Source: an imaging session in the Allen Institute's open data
# In ten somatostatin cells, the picture decides what running does

Running is often described as turning up a volume control in the visual cortex. Ten inhibitory neurons in one mouse did not behave that simply. When the mouse ran, their responses to three familiar photographs more than doubled. Their responses to three others did not grow at all, and two of those may have shrunk. The cells preferred different pictures, yet they largely agreed on which pictures running should amplify.

The same cells held a second surprise. Over an hour of unrewarded viewing they did not tire. On average the opening part of the response stayed about the same, while the part that followed roughly doubled. Running and the arrival of a different picture strengthened both parts, the later one somewhat more. Together these results suggest inhibition whose strength and duration depend on the scene, on behaviour and on recent history.

## The cells and the experiment

Somatostatin (Sst) cells are one of the main classes of cortical inhibitory neuron. Other work has shown that in the upper layers they collect excitation from surrounding pyramidal cells and return inhibition, largely onto dendrites. This lets a large stimulus suppress the response to its own centre (Adesnik et al., 2012). Their excitatory synapses strengthen during a burst of input, so their inhibition tends to arrive with a delay (Stachniak et al., 2023). They also inhibit, and are inhibited by, interneurons that make vasoactive intestinal peptide (VIP). VIP cells are active during running and favour faint stimuli, whereas Sst cells favour high contrast (Millman et al., 2020).

The ten cells here lay in a single plane 275 micrometres deep in primary visual cortex, around lower layer 2/3, in a five-month-old male. They made the calcium indicator GCaMP6f and were imaged 31 times a second. The mouse had been trained to lick when a repeating picture changed, and had met these eight pictures in eleven earlier sessions. This was its first passive session of this kind, with the spout withdrawn and nothing to earn.

For an hour, pictures appeared for 250 milliseconds every 750 milliseconds. The picture changed 354 times, and 208 expected flashes were left out. Five minutes of grey screen came before and after, followed by ten showings of a 30-second film. The mouse mostly sat still. It ran during 12% of the flashes, in 22 bouts, at a gentle average of 4.4 centimetres per second.

Below, a response means the rise in fluorescence 100 to 400 milliseconds after a picture appears. Resting fluorescence includes a large background, so percentages above rest understate the change inside a cell. The pictures are lettered A to H in order of how much running amplified them. Ranges in brackets are 95% intervals within this session.

## Ten inhibitory cells can identify the picture

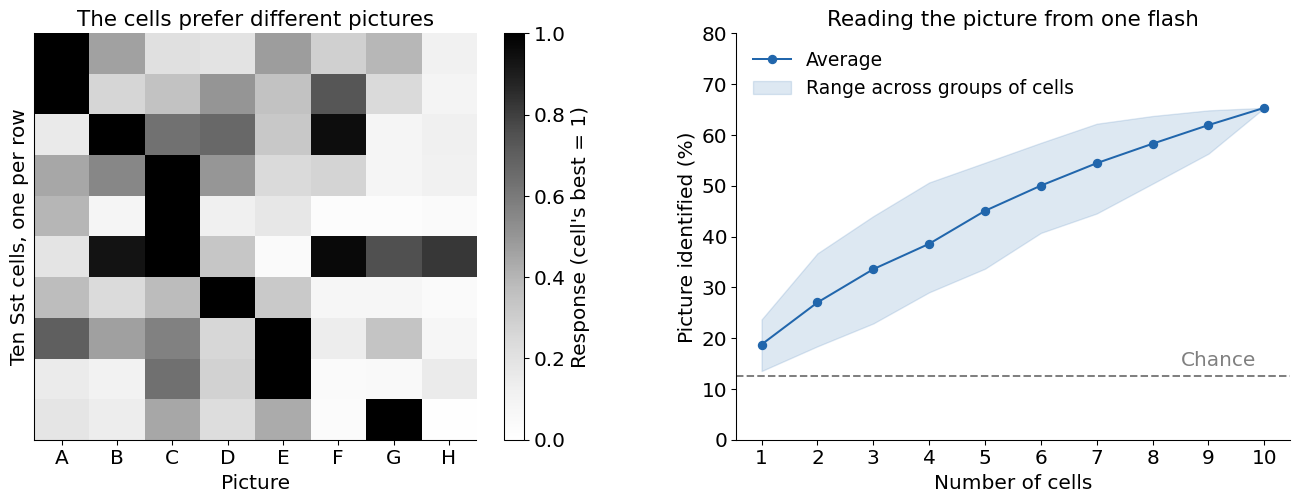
All ten cells responded to the pictures, and most responded at least a little to most of them: 69 of the 80 combinations of cell and picture gave a reliable response, or 57 with the surrounding glow fully subtracted. But the cells had clear preferences. The typical cell responded 2.9 times as strongly to its best picture as to its middle-ranking one, and six different pictures were the favourite of at least one cell. The preferences of two cells were on average almost unrelated, with a correlation of 0.09. Each cell's own preferences held from the first half hour to the second, with correlations of 0.80 or more.

The group therefore carried a good deal of information. On held-out flashes, one cell identified the picture 19% of the time, five cells 45% and all ten 65%, against a chance level of 12.5%. Accuracy was still climbing at the tenth cell, and four successive flashes raised it to 87%. The average of the ten cells managed only 20%, so the information lay in which cells were active. The same cells reported behaviour less well. They ranked a running flash above a still one 69% of the time, where guessing gives 50%.

The likely explanation is that each Sst cell draws on its own sample of pyramidal cells, or its own patch of the scene. Consistent with shared inputs, pairs with similar preferences also fluctuated together more from flash to flash (a correlation of 0.49 across pairs).

## Running amplifies some pictures and not others

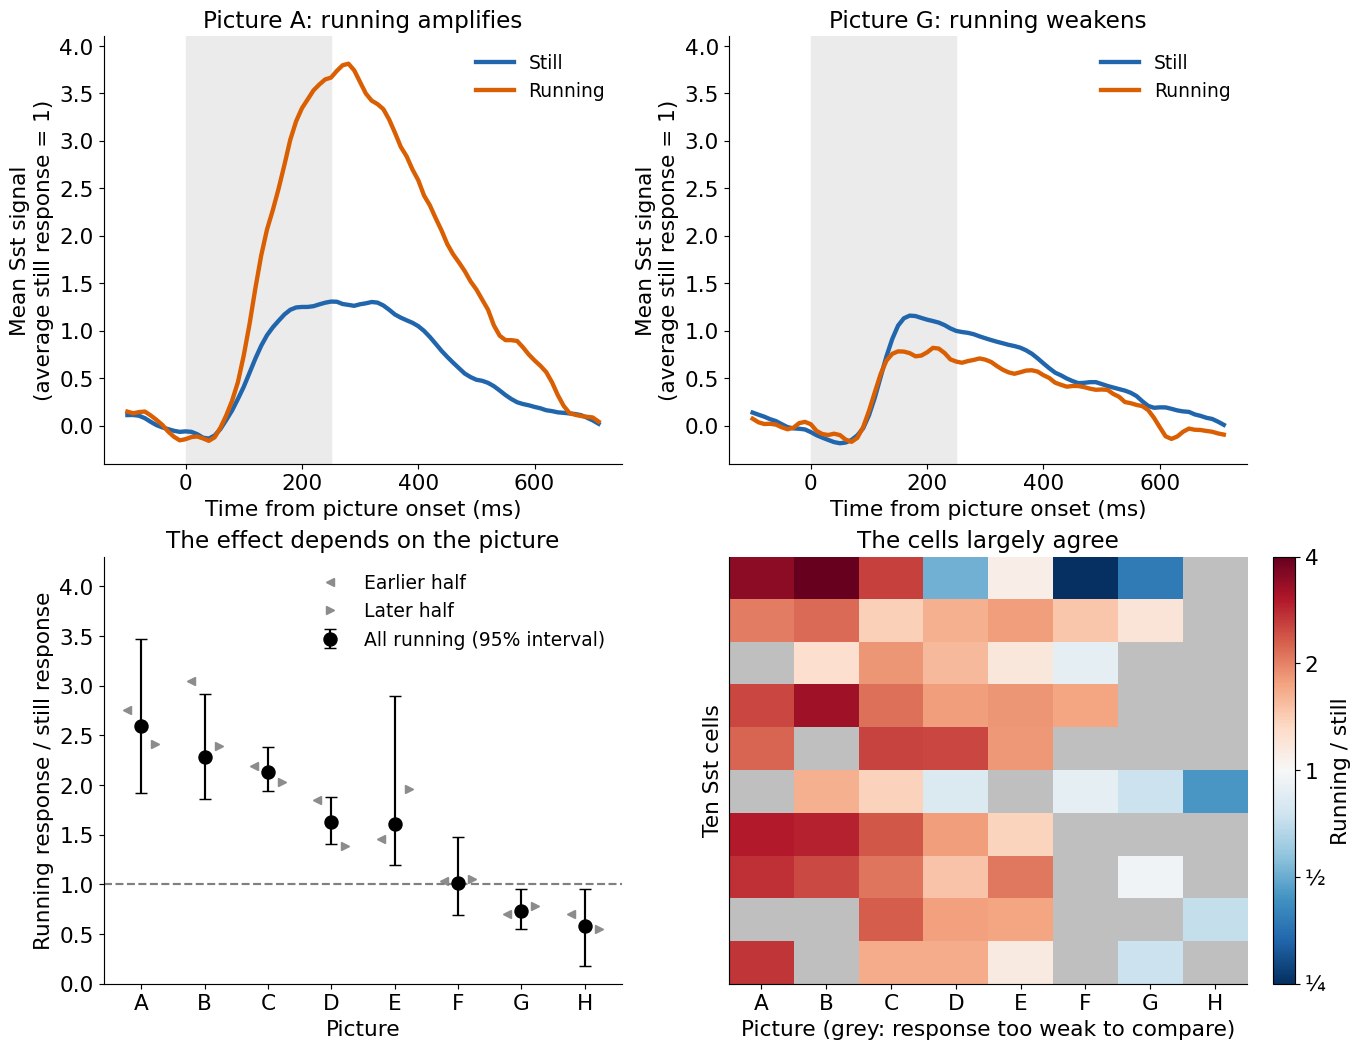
Averaged over pictures, running multiplied the response by 1.7 (1.6 to 2.0), and eight of the ten cells showed a reliable increase. That average hides a wide spread. The factor was 2.6 for picture A, 2.3 for B and 2.1 for C. It was 1.6 for D and E, 1.0 for F, 0.73 for G and 0.58 for H, each from about 50 to 100 running flashes. No spread this large arose in 2,000 comparisons with the running record shifted in time. The pattern also repeated between the earlier and later halves of the running, with a correlation of 0.93. The two decreases are the least certain part. That for G only just exceeded chance, and that for H fell within chance once time in the session was allowed for.

The cells moved together. Nine or ten of them increased their responses to each of A, B and C, and no more than half did so for F, G or H. Among responses large enough to compare, the identity of the picture accounted for 58% of the variation in the running effect, and the identity of the cell for 27%.

The three pictures that gained nothing were among the weaker drivers of the group, but running did not merely make strong responses stronger. Pictures B and G drove the group equally in the still mouse, yet one response more than doubled and the other fell. One cell strongly preferred G. During running its response to that favourite dropped from 25% to 17% above resting fluorescence, while its response to A rose from 4% to 9%. Eight cells kept their favourite picture, but the shared push made the cells more alike, raising the average correlation between their preferences from 0.06 to 0.28.

Running speed was similar for all eight pictures. The gap between amplified and unamplified pictures survived when gaze was restricted to near its usual position, when brain movement was small, when background fluorescence was fully subtracted, and when time in the session was allowed for. Arousal without running did much less. In the still mouse, a pupil 19% wider went with a response only 13% larger, with a hint of the same ordering of pictures.

Other work shows that the effect of running on Sst cells depends on what the animal sees. It is weak or negative in darkness, positive during visual stimulation, and greatest for large stimuli (Pakan et al., 2016; Dipoppa et al., 2018). This session shows a comparable dependence among ordinary full-screen photographs. A plausible mechanism is that running strengthens two opposed inputs, excitation from pyramidal cells and inhibition from VIP cells. Pictures that fill this part of the visual field with strong contrast would tip the balance towards Sst cells, and others would tip it towards VIP cells. That is a guess, because neither the content of the pictures nor VIP activity was available here.

## The response has an early and a late part, and both can change

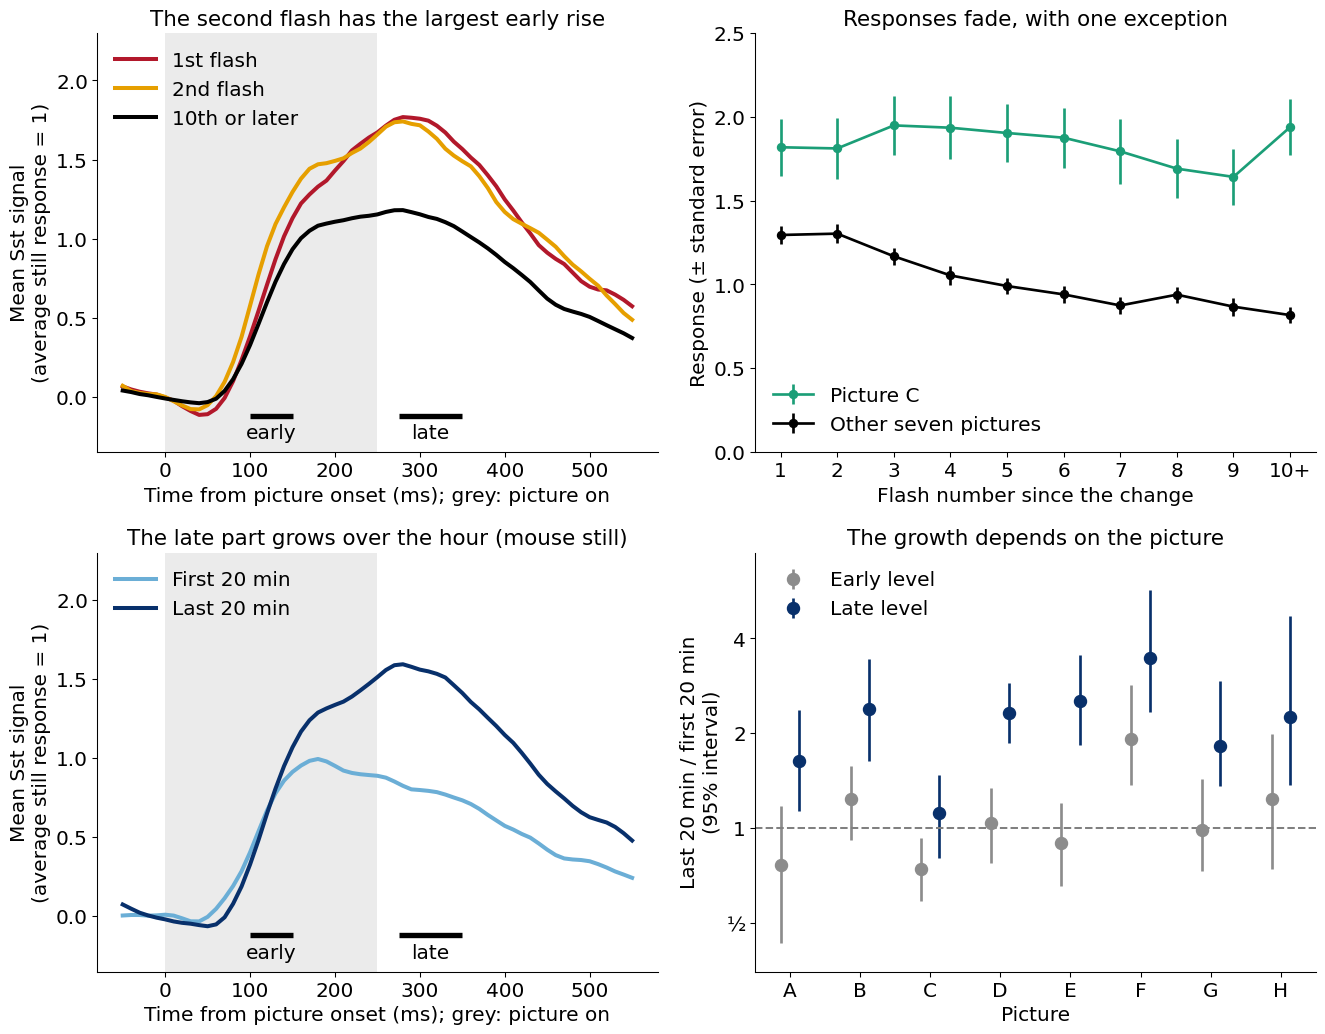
The cells began to respond 80 to 105 milliseconds after a picture appeared and reached half their peak at 104 to 136 milliseconds. That spread is about one imaging frame, and partly reflects the order in which the microscope scanned the cells, so it cannot show that one cell acts before another. The picture mattered as much as the cell: a single neuron reached half its peak at 100 milliseconds for one picture and at 148 for another.

After the first steep rise, the average signal slowed and then climbed again to a peak near 280 milliseconds. The early level, at 100 to 150 milliseconds, usually changed less than the late level, at 275 to 350. The first flash of a different picture, compared with a much-repeated one, raised the early level by 22% and the late level by 53%, a reliable difference. Running raised the early level by 35% and the late level by 87%, although allowing for calcium left over from the previous flash narrowed this to 57% against 87%. The start was far from fixed. Running doubled the early level for picture A, and the second flash of a picture raised early and late levels alike, by about half.

This fits what is known of Sst inputs. The first rise probably follows the initial volley through the cortex. The continuation would depend on how long pyramidal cells keep firing, and synapses that strengthen with use would magnify any difference in that firing. Calcium accumulates, so the two levels are overlapping views of one response and need not come from separate pathways.

## The second flash is as strong as the first, and quicker

Responses faded as a picture repeated, but not at once. Relative to the tenth and later flashes, the first flash after a change gave a response 43% larger (34 to 53%), and the second gave one 42% larger. The excess was 32% on the third flash, 17% on the fifth and 9% on the seventh. It thus took about three seconds to halve. Six cells showed a first-flash excess of 50 to 80%, and the other four showed 21% or less.

The second flash brought the group to half its peak at 116 milliseconds, against 130 for the first, a lead of 14 milliseconds (8 to 20). Nine of ten cells had a larger early signal on the second flash. The tenth and later flashes, though weaker, were about as quick, at 119 milliseconds, so it is the first flash that stands out as slow to build. Brief inhibition of Sst cells when the picture changes could cause this, as could synaptic facilitation that lingers from one flash of a picture to the next.

Picture C, the strongest driver of the group, was an exception to the fading. Its first flash gave 0.94 times the response of its late repeats (0.77 to 1.15), whereas the other seven pictures gave 1.3 to 2.0 times. The background fluorescence, which presumably comes mostly from the processes of Sst cells, did show some fading to C, so this exception may belong to these particular cells. Sst cells are known to include both depressing and sensitising kinds (Heintz et al., 2022). Here the balance also varied with the picture shown.

## Over the hour, the late response grows

In the first twenty minutes, with the mouse still, the average signal peaked at about 180 milliseconds and began falling while the picture was still on the screen. In the last twenty minutes it kept climbing until about 280 milliseconds. The ratio of late to early level rose from 1.1 to 2.1, with most of the shift between minutes 20 and 40. It rose in all ten cells and for all eight pictures. Allowing for each cell's resting brightness, the early level changed by a factor of 1.04 (0.94 to 1.15) and the late level by 1.96 (1.73 to 2.20).

Again the picture mattered. For F, the late level grew 3.5 times and even the early level nearly doubled. For C, the late level barely changed, at 1.1 times, and the early level fell by a quarter.

There is a serious rival explanation, because the focal plane evidently drifted. Five cells brightened by 1.5 to 2.5 times, and five dimmed to between about a half and two thirds. The apparent growth of each cell's overall response followed its brightness closely, and the allowance for this is imperfect, leaving a late growth of 1.6 times in the brightening cells and 2.4 in the dimming ones. But a change of focus should scale the early and late parts of a response together, and both groups changed shape by about the same amount. The background fluorescence agreed, with its early level down 4% and its late level up 61%. The timing of the first rise stayed within about 15 milliseconds throughout.

Arousal is the other candidate, since the pupil widened by about 30% over the hour. Against this, moments with a wide pupil had no higher late-to-early ratio than moments with a narrow one in the same third of the session. A slow change of state, or slowly increasing light on the retina, still cannot be excluded.

Repeated flashes gained more than first flashes did, so the advantage of a changed picture shrank from 80% in the first third of the hour to 35% in the last. In other experiments, Sst cells in layer 4 become more active as a grating grows familiar over days (Hayden et al., 2021). It is tempting to see a faster version here, with sustained inhibition building up against a sequence that no longer leads to reward. One session cannot distinguish such learning from a change of state.

## Without a picture, the cells are nearly silent

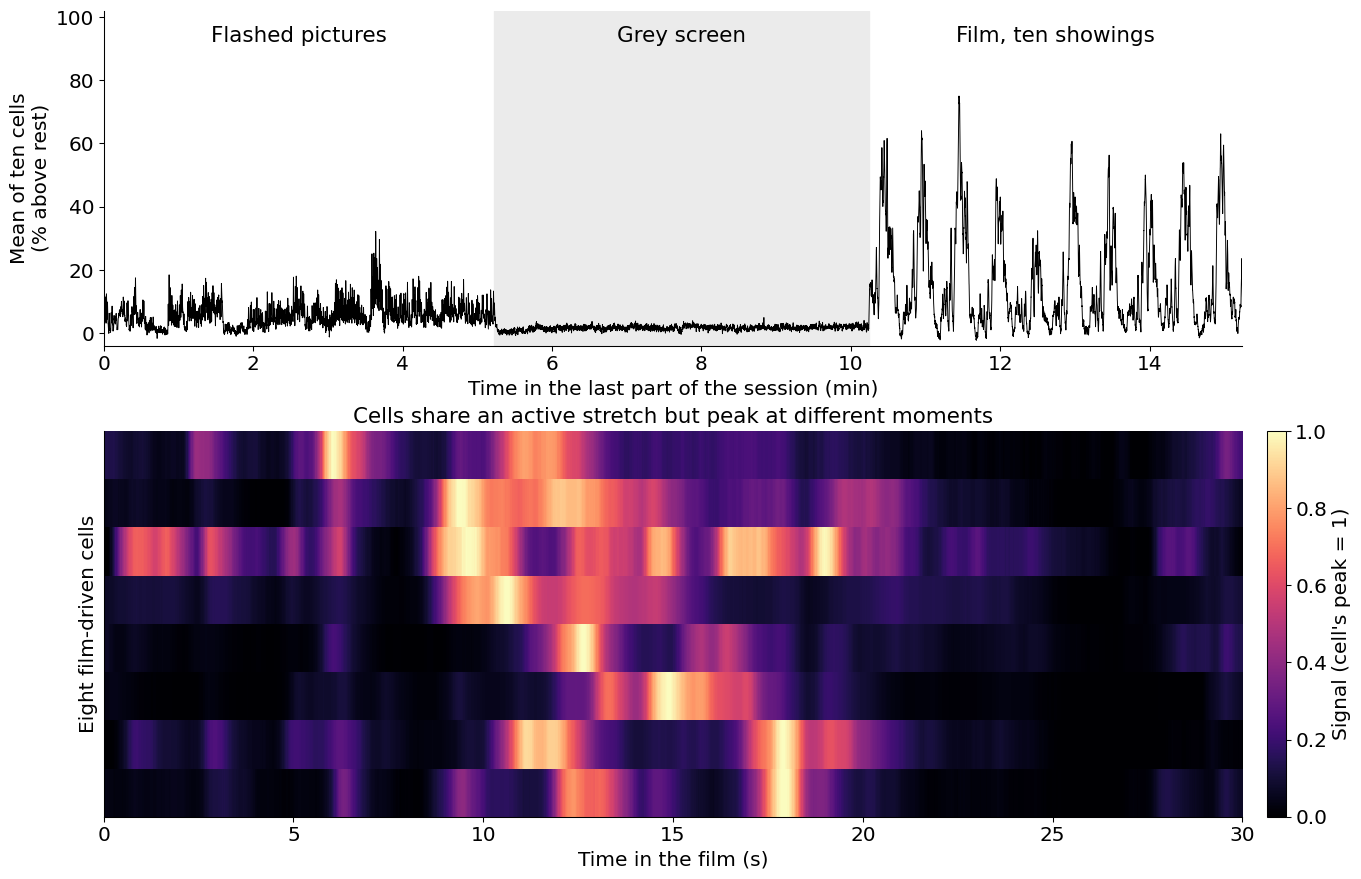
During the pictures, the cells produced between 1.5 and 18 large calcium events per minute. During ten minutes of grey screen, eight of the ten produced none. That period included about a minute and a half of running, which raised fluorescence by at most about 2% in any cell. Even most picture responses were too small to count as events, so isolated spikes or steady slow firing could have gone unseen. Still, running had little effect without something to look at. This differs from the report that running activates most Sst cells in front of a grey screen (Dipoppa et al., 2018), perhaps because this mouse ran so slowly.

An omitted flash likewise excited none of the cells. Their signals simply continued to decay. Nor did the pause restore the response: the next flash gave 1.05 times the usual response, or 0.85 times after allowing for leftover calcium. A changed picture therefore did something that an extra 750 milliseconds of rest did not.

In other work on this task, VIP cells do roughly the opposite. They ramp up during omissions and are suppressed by familiar pictures (Garrett et al., 2020). The Sst cells here could supply that suppression, and their silence would leave VIP cells free to ramp. They showed no sign of anticipating the missing picture themselves.

## A film drives most of them far harder than the trained pictures

For eight cells, the peak of the average film response was 2 to 15 times the peak for their best picture in the last quarter hour of flashes, with a median of 3.5. The cell with the largest difference reached 15% above rest for its best picture and 216% for the film. These responses were highly repeatable, with correlations of 0.70 to 0.88 between single showings. They remained 1.8 to 12 times the picture response in the five showings when the mouse did not run, although its pupil was still wider than during the pictures. The other two cells responded only about half as strongly to the film as to their best picture.

The eight cells concentrated 58 to 91% of their activity in the same eleven seconds of the film, but peaked at different moments. From one held-out showing, the group identified which of the 30 seconds was on screen 76% of the time.

Continuous, moving stimulation should suit cells whose inputs strengthen during sustained firing. It also lets calcium build up, so the ratios probably overstate the difference in firing rate. Still, the average picture response used only a small part of most cells' calcium range.

## What this suggests about the circuit

In this one patch of cortex, Sst cells were strongly active only with something to see, and they distinguished between scenes. Running, repetition and the passing hour all changed their responses, each by an amount that depended on the picture. If their output follows their calcium signal, pyramidal cells meet inhibition that is adjusted scene by scene, and over the hour that inhibition lasts longer into each flash. The evidence is ten cells, selected for being active enough to see, in one mouse. Recording pyramidal and VIP cells alongside them would show whether the Sst cells create this flexibility or inherit it.

